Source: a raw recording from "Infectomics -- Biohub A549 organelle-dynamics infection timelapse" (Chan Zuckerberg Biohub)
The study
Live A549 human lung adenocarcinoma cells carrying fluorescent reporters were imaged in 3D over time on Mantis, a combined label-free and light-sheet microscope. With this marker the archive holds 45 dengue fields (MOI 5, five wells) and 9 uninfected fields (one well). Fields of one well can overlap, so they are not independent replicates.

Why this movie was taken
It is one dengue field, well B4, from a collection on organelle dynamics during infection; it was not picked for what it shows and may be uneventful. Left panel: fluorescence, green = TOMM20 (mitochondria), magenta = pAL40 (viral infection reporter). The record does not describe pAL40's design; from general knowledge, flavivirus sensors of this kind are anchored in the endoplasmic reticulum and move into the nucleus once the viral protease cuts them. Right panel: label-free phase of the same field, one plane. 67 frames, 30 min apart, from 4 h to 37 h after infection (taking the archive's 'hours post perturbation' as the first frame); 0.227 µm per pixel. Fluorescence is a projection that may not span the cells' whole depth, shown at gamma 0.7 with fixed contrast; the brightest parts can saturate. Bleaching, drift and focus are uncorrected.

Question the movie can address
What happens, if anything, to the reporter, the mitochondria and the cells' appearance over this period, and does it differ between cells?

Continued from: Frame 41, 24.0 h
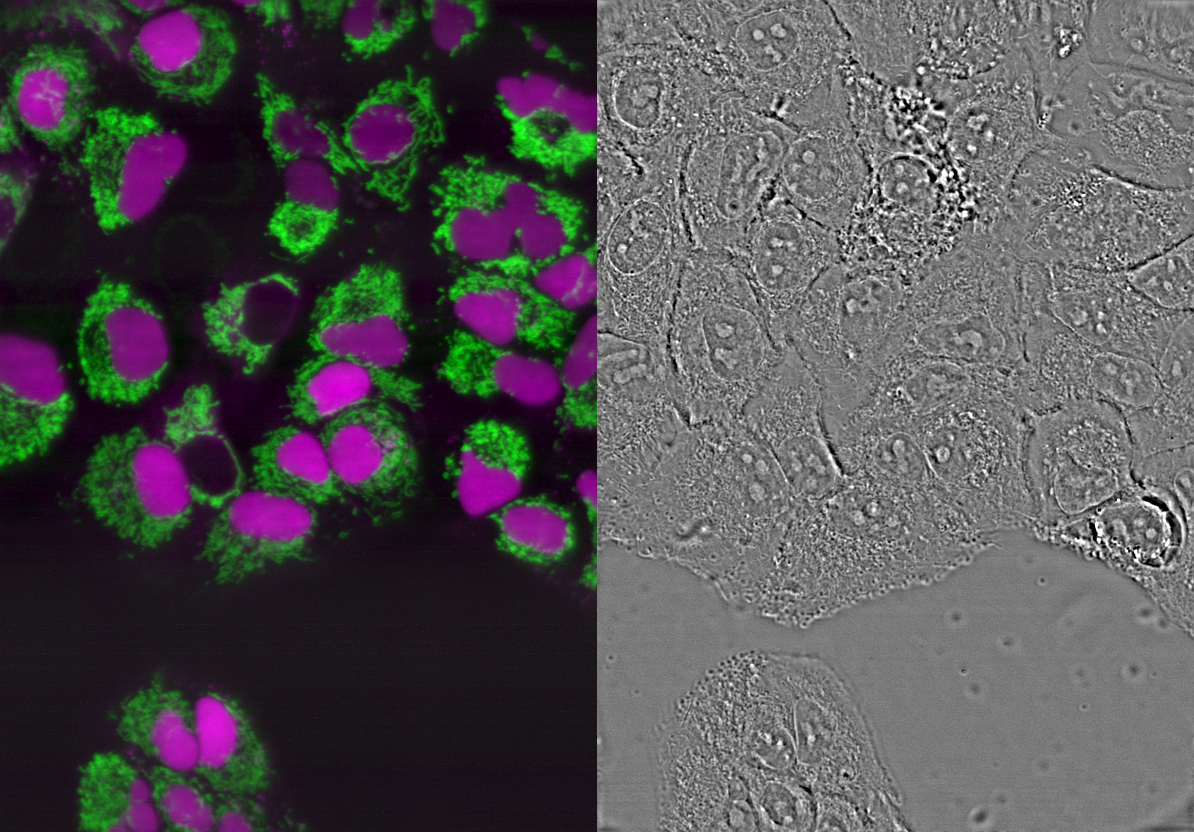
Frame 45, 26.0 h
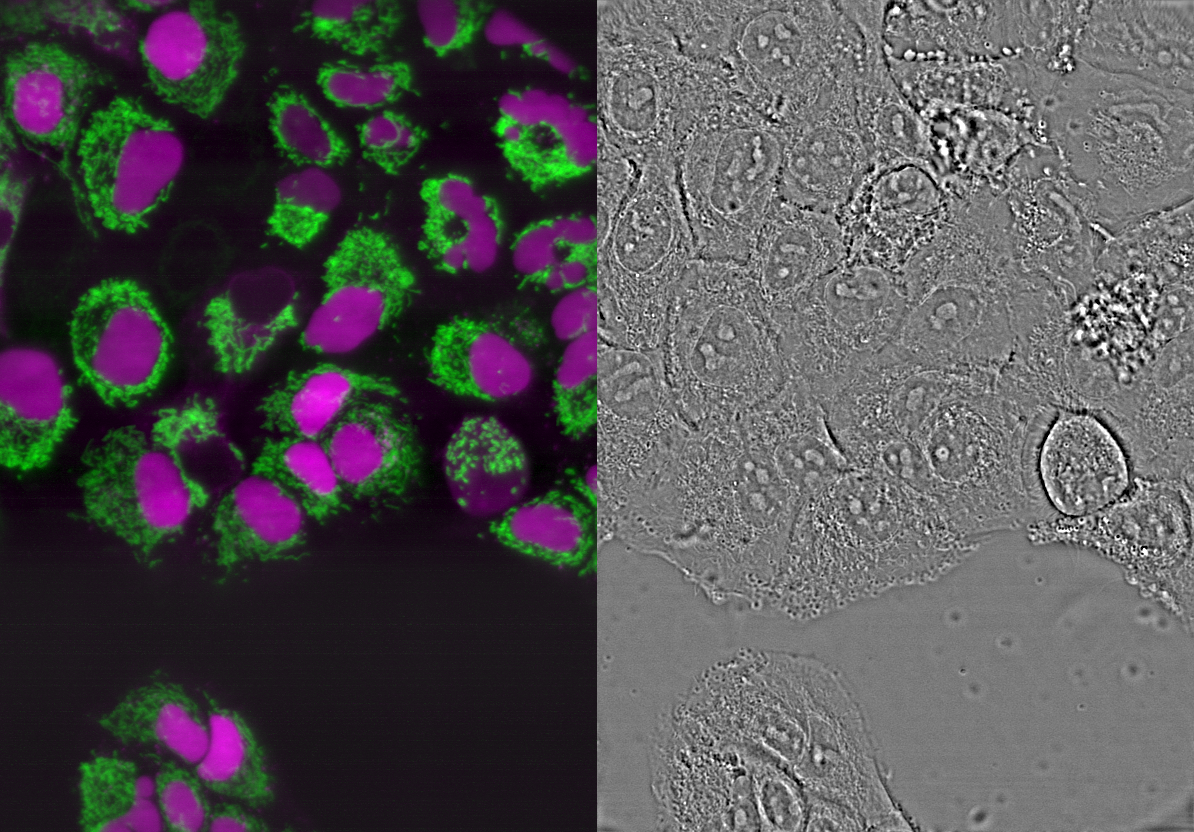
A second reporter-positive cell probably dies while others still divide. In the upper right-hand island, the cell below the multilobed-nucleus cell keeps a bright nucleus through 25 h. By 25.5 h that nucleus is smaller and dimmer amid blebbing, and by 26 h pAL40 and TOMM20 are lost there and a refractile blebbed mass remains, much like the first death. Two such deaths are suggestive, but viral cause remains unproven.

The multilobed cell rounds as one unit at 24.5 h, cleaves at 25 h and yields two pAL40-positive daughters, making overlapping cells unlikely. By 26 h their nuclei are curved or ring-like, with mitochondria in the hollows, so the abnormal architecture re-forms after mitosis, perhaps from chromosome missegregation.

A moderate responder near the first corpse also divides, its daughters regaining pAL40. Another responder above the free margin is round at 26 h with dispersed reporter and short mitochondria, probably entering mitosis. The refractile margin cell has re-spread, and the dark-nucleus daughters still exclude pAL40.

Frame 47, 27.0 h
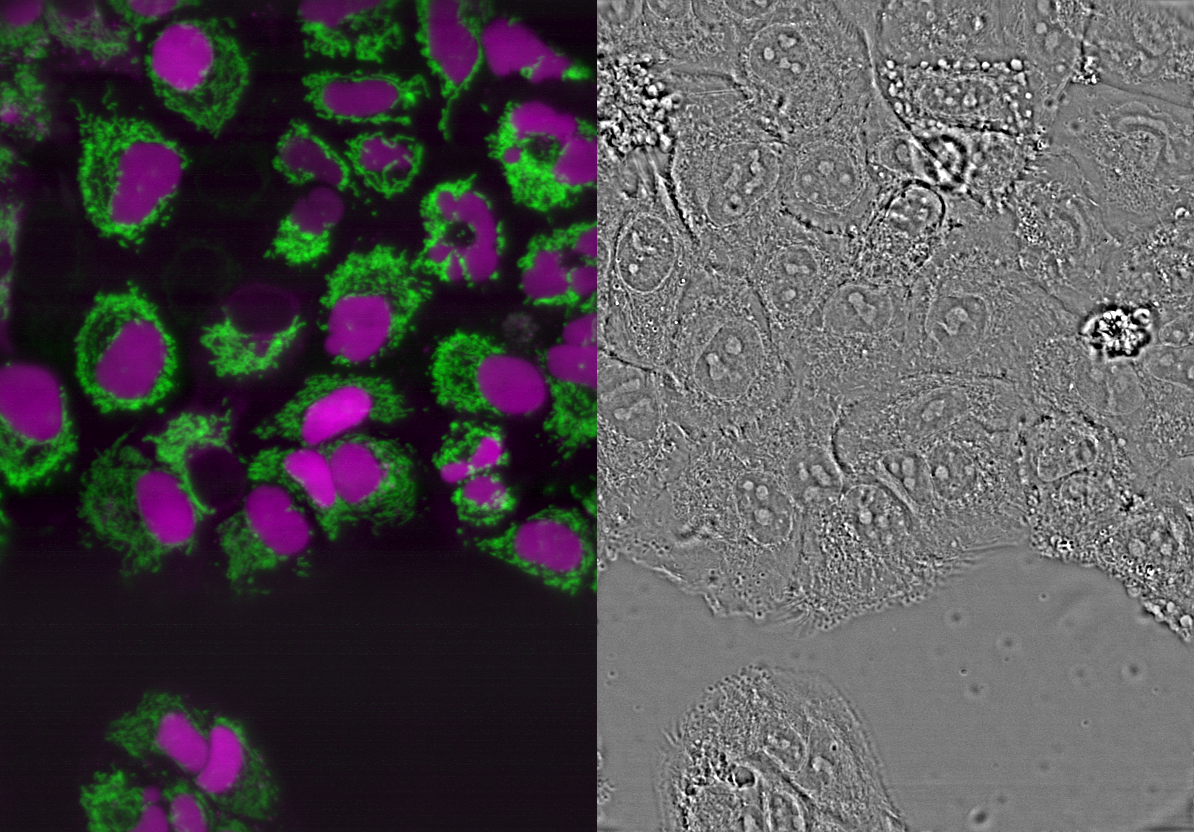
A third reporter-positive cell probably dies, again abruptly. The cell at the left edge of the upper island keeps a pAL40-bright nucleus and surrounding mitochondria through 26.5 h. By 27 h its nuclear signal is gone, only faint TOMM20 haze remains, and refractile blebs occupy its place. That fits apoptosis or lysis. All three deaths have struck reporter-positive cells, but most cells are now positive, so viral cause is still unproven. The second corpse draws into a compact mass by 26.5 h, perhaps as neighbours close in beneath it.

The rounded responder above the free margin was in mitosis: it cleaves between blebbing daughters at 26.5 h, and by 27 h pAL40 has returned to both. The upper daughter appears to hold two separate nuclear bodies, possibly from missegregation, though a lobed nucleus could look similar. Its mitochondria were shared between the daughters.

The multilobed daughters keep their curved nuclei with mitochondria in the clefts, and the dark-nucleus pair still excludes pAL40.

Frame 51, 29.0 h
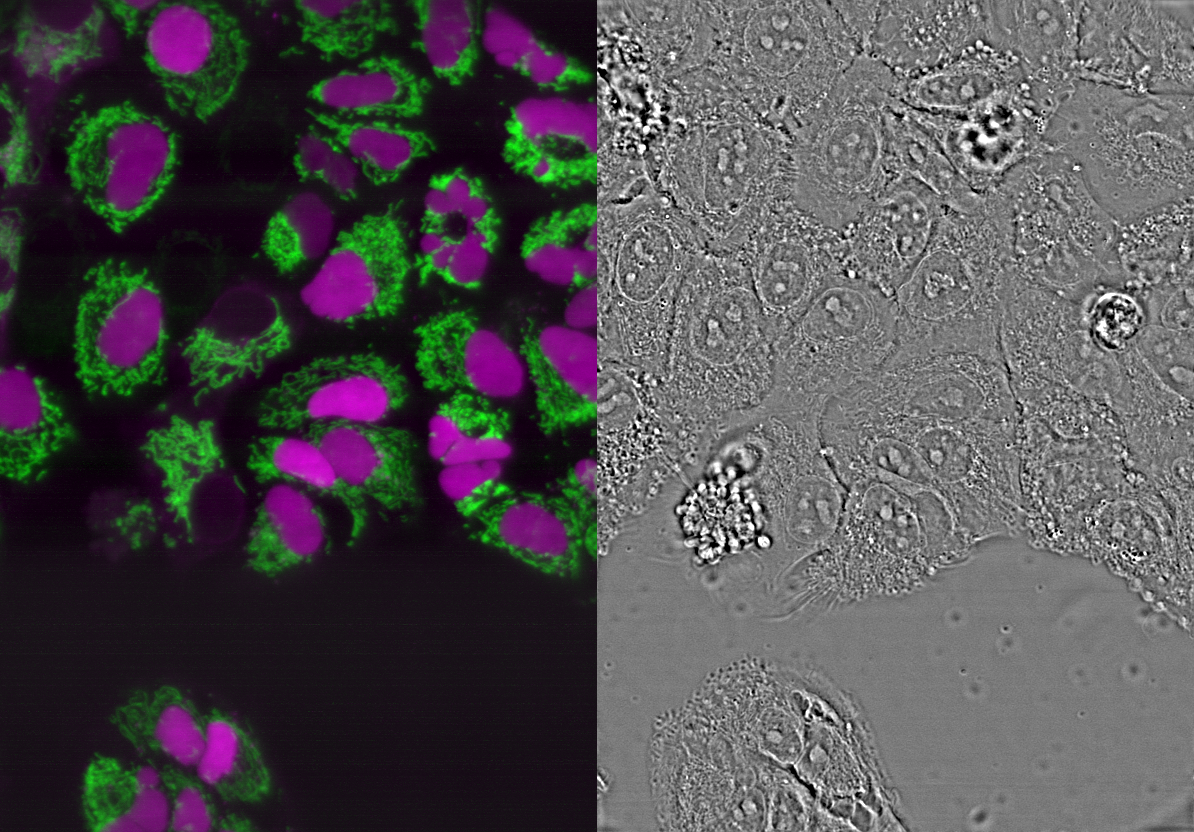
A fourth reporter-positive cell probably dies, and it comes from the lineage that responded first: it is one of the lamella cell's two daughters, at the upper island's free margin. Its nucleus is bright and its mitochondrial network spread through 28.5 h; by 29 h nuclear pAL40 is gone, only faint TOMM20 clumps remain and refractile blebs cover its place. Loss of the nuclear pool suggests membrane rupture or late apoptosis. The adjoining dark-nucleus daughter survives and still excludes the reporter, as does its sister, and its mitochondria fan out, perhaps as it spreads into freed space.

Another early responder takes a different course. The outer cell at the island's left edge turns granular at 28.5 h and by 29 h its cytoplasm holds small vacuoles around a nucleus that keeps its pAL40. Swollen ER or endosomes could produce this.

In the newest daughters, nuclei enlarge quickly by 27.5 h and mitochondria regroup beside them; the upper one keeps a cleft nucleus, still consistent with missegregation. The multilobed daughter's nucleus becomes more petal-like. Mitochondria of other responders remain largely threadlike up to 29 h, so any damage preceding death is brief or unseen. In the lower island, a gap opens between neighbours by 28.5 h, suggesting weakened contacts.

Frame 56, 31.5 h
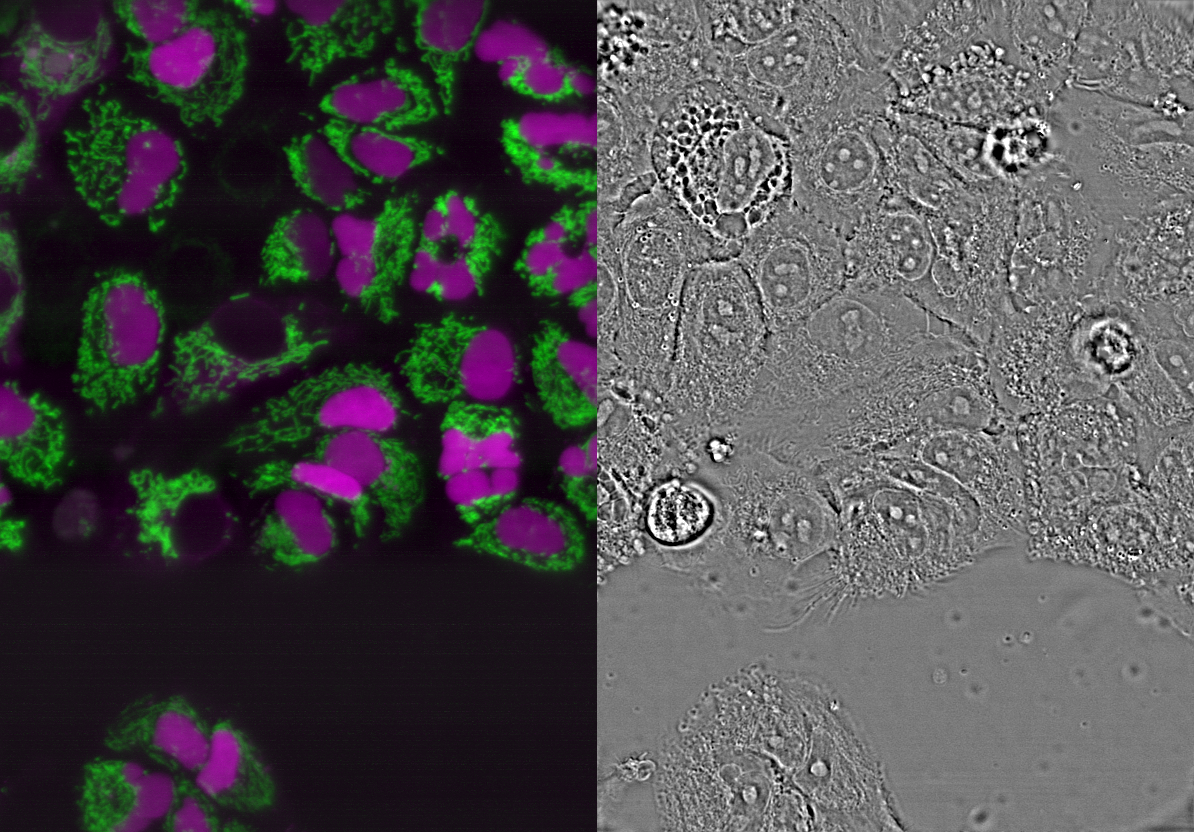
A second early responder, in the upper left of the main island, undergoes rapid cytoplasmic vacuolation without dying. Its cytoplasm turns granular and vacuolar by 30.5 h, and by 31 h large vacuoles pack around the nucleus. The pAL40-bright nucleus is pushed aside and indented, and the mitochondria are spread apart into shorter pieces, probably by the crowding. Swollen ER is plausible because dengue replicates there and heavy viral protein load stresses it, but endosomes or macropinosomes could look the same. Retained nuclear pAL40 argues against nuclear rupture so far. The left-edge responder's vacuoles become clearer by 29.5–30.5 h, and it too keeps its nuclear reporter and its mitochondria, so two of the earliest responders now share this change.

The fourth corpse draws its blebs into a smooth, compact body by 30 h, then rounds further. One responder's oval nucleus gradually becomes bilobed without mitotic rounding, so nuclear deformation need not follow division. The lower-island gap narrows to a line by about 31 h, so those contacts had loosened only partly. Both dark-nucleus daughters still exclude pAL40, and mitochondria in most other responders stay threadlike.

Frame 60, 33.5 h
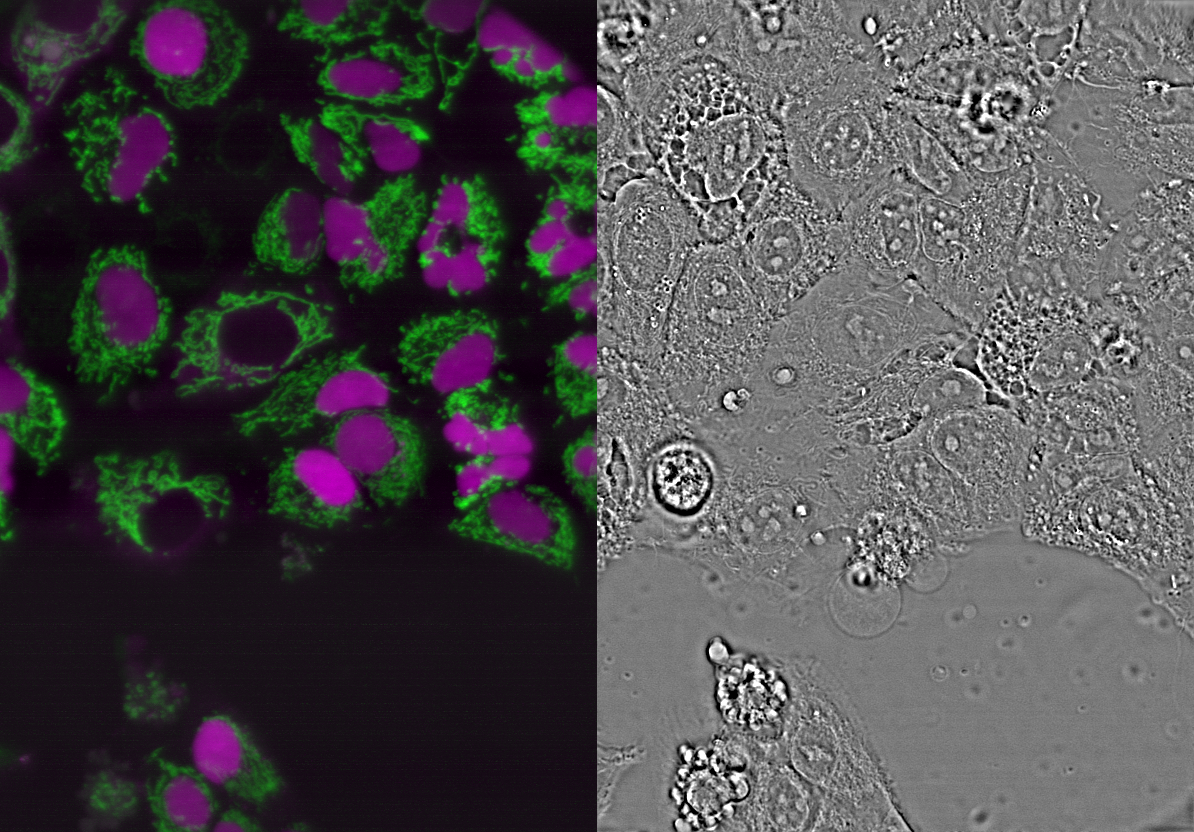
Death now accelerates among reporter-positive cells, with three more probable losses bringing the total to seven. At the upper island's free margin the lamella cell's second daughter collapses into blebs by 32 h, so both daughters of the first strong responder die, about 3 h apart; by 33.5 h its remains carry thin-walled balloons, suggesting membrane failure. Its neighbour's flattened nucleus becomes oval and its mitochondria spread out, probably because crowding has eased.

In the lower island the gap between neighbours reopens by 32 h, then two adjoining cells bleb together at 33 h. The upper one keeps pAL40 in a nucleus shrunken to roughly 65 µm² while its TOMM20 fades; the lower one has already lost its nuclear pool but still holds some TOMM20. By 33.5 h neither has nuclear signal. Shrinkage before reporter loss favours apoptosis with later leakage in the upper cell, while the order differs in its neighbour. Shared infection timing could explain the synchrony.

Another responder vacuolates strongly by 32.5–33 h, but its nucleus and threadlike mitochondria persist. The upper-left vacuolated cell also survives, so vacuolation is not immediately lethal. Both dark-nucleus daughters survive and still exclude pAL40; the upper one's mitochondria form long threads around its nucleus.

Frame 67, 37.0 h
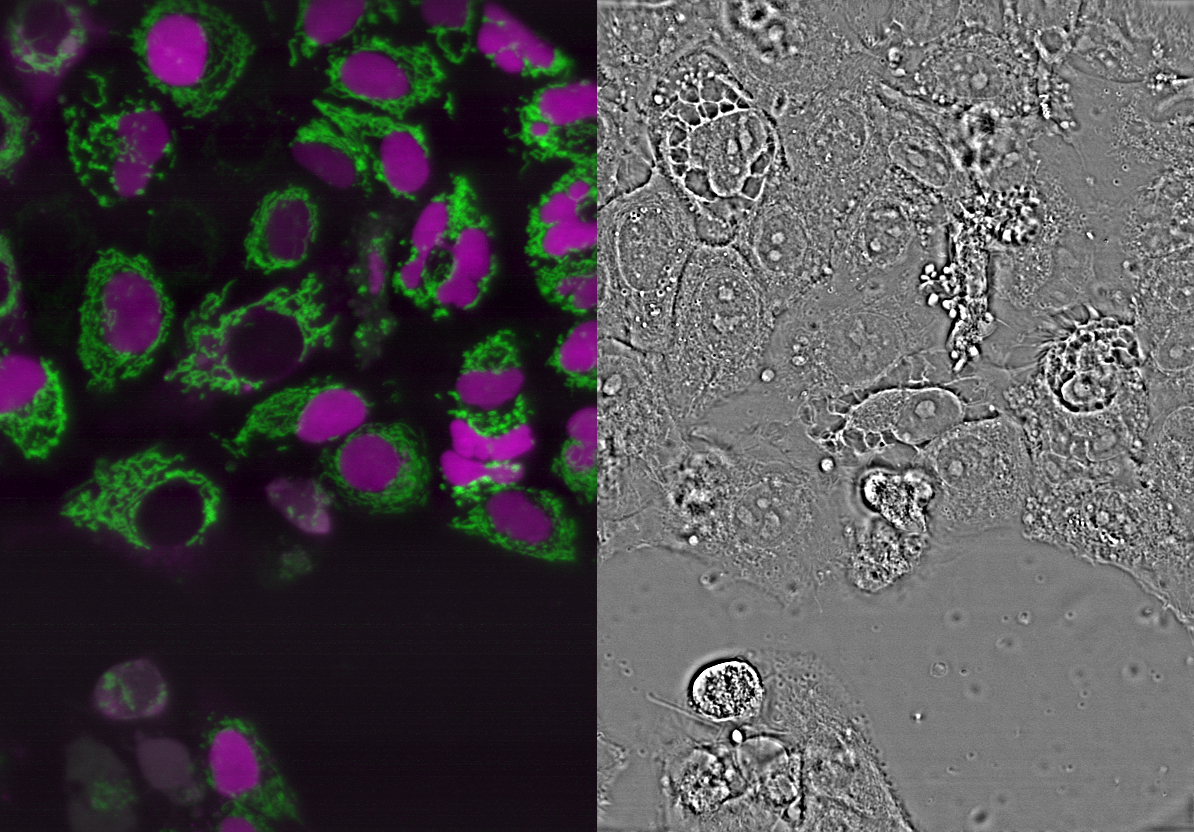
Reporter-positive cells keep dying to the end of the recording, with three more probable losses bringing the total to at least ten. A daughter from the 19 h division of the puncta-rich cell's neighbour is intact at 34.5 h; by 35 h its pAL40 pool has dispersed and its mitochondria have clumped, and its remains then compact. The upper-island responder with the bilobed nucleus has lost its TOMM20 network by 36 h, while its nucleus, now smooth and not shrunken, still holds pAL40, which escapes by 36.5 h. Without the shrinkage seen earlier, a lytic route is possible here, so routes may differ. A lower-island responder also fades by 36 h beside its dead neighbours.

In the upper-left vacuolated cell, small vacuoles give way to fewer, larger ones, probably by fusion, yet nuclear pAL40 persists. The last cell to vacuolate draws its vacuoles around the nucleus; its mitochondria thin into pieces by 36 h, then regroup.

Both dark-nucleus daughters survive and exclude pAL40. They are not alone: two partly visible cells at the upper left edge also keep reporter outside their nuclei, and one rounds at 36 h and re-spreads by 36.5–37 h, possibly through mitosis. Death is thus confined to responders, but causation remains unproven; most survivors' mitochondria stay threadlike.

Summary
Dengue translates its polyprotein at the ER, where the viral protease would cut an ER-anchored sensor such as pAL40 (assumed design) and free it to enter the nucleus. At 4 h most nuclei exclude pAL40. The lamella cell and two left-hand cells brighten in their nuclei from about 6–8 h, close to the 8 h onset seen with a comparable sensor (PMC9640912). The lamella cell then divides (11–12.5 h): the nuclear pool disperses as it rounds and refills both daughter nuclei. Responses spread mainly between 10 and 16 h, when most reporter-expressing cells are positive. Responders keep dividing until at least 26.5 h, their mitochondria scattering at mitosis, then regrouping as threads. One dark-nucleus cell divides at 19 h and both daughters largely exclude pAL40 to 37 h. From 23.5 h responders begin to collapse abruptly, with at least ten probable deaths by 37 h, clustered after 31.5 h and including both lamella daughters (29 and 32 h). Other responders vacuolate from about 29 h but survive. The population thus moves from ordinary migration and division toward reporter response, then partial death.

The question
The movie answers it partly. The reporter clearly moves to nuclei, at different times and strengths in different cells (compare 4, 9 and 16 h). Two uninfected fields, with cells dividing, show no such nuclear accumulation through 37 h, so the response goes with infection. Exceptions at 37 h are the two sisters and two partly visible left-edge cells; nearly TOMM20-negative cells carry too little reporter to score. Appearance changes late: blebbed remains at 26 h, vacuoles and many corpses at 37 h. At least two cells also die in one uninfected field, so some death is background, but it is clearly rarer there. Mitochondria show no consistent infection-linked change; lasting disruption accompanies vacuolation or death. TOMM20 dims by about half, but by 40–55% in uninfected fields too, so the fading is not an infection effect. Subtle changes in length were not measured. All probable deaths struck reporter-positive cells, but negative cells are few and all uninfected fields share one well, so viral killing is supported, not established.

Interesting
1. The pAL40-excluding state passes to both sisters and lasts 18 h among responders. The lineage may be uninfected, restrictive to replication or poor in cleavable sensor. The persistence is well supported, and slow import after mitosis is unlikely; its cause is unknown. Staining for dengue RNA and NS3 after imaging, plus a protease-positive control, would separate these.

2. The three earliest responders take different courses: both lamella daughters collapse, each within a frame, whereas the two left-hand cells vacuolate around nuclei that still hold pAL40, the strongly vacuolated one surviving at least 6 h. This may mean separate stress and death routes. The contrast is fairly sure; vacuole origin is a guess. ER and endosome markers, dextran uptake, and caspase and membrane-integrity dyes would test it.

3. A multilobed-nucleus cell divides at 25 h, and its daughters rebuild curved, lobed nuclei with mitochondria in the clefts. Chromosome missegregation or altered lamina or cytoskeleton could explain this. Recurrence is well supported; a viral cause is unlikely, as the shape predates clear response and lobed nuclei are also common in uninfected fields. Histone and lamin reporters would help.

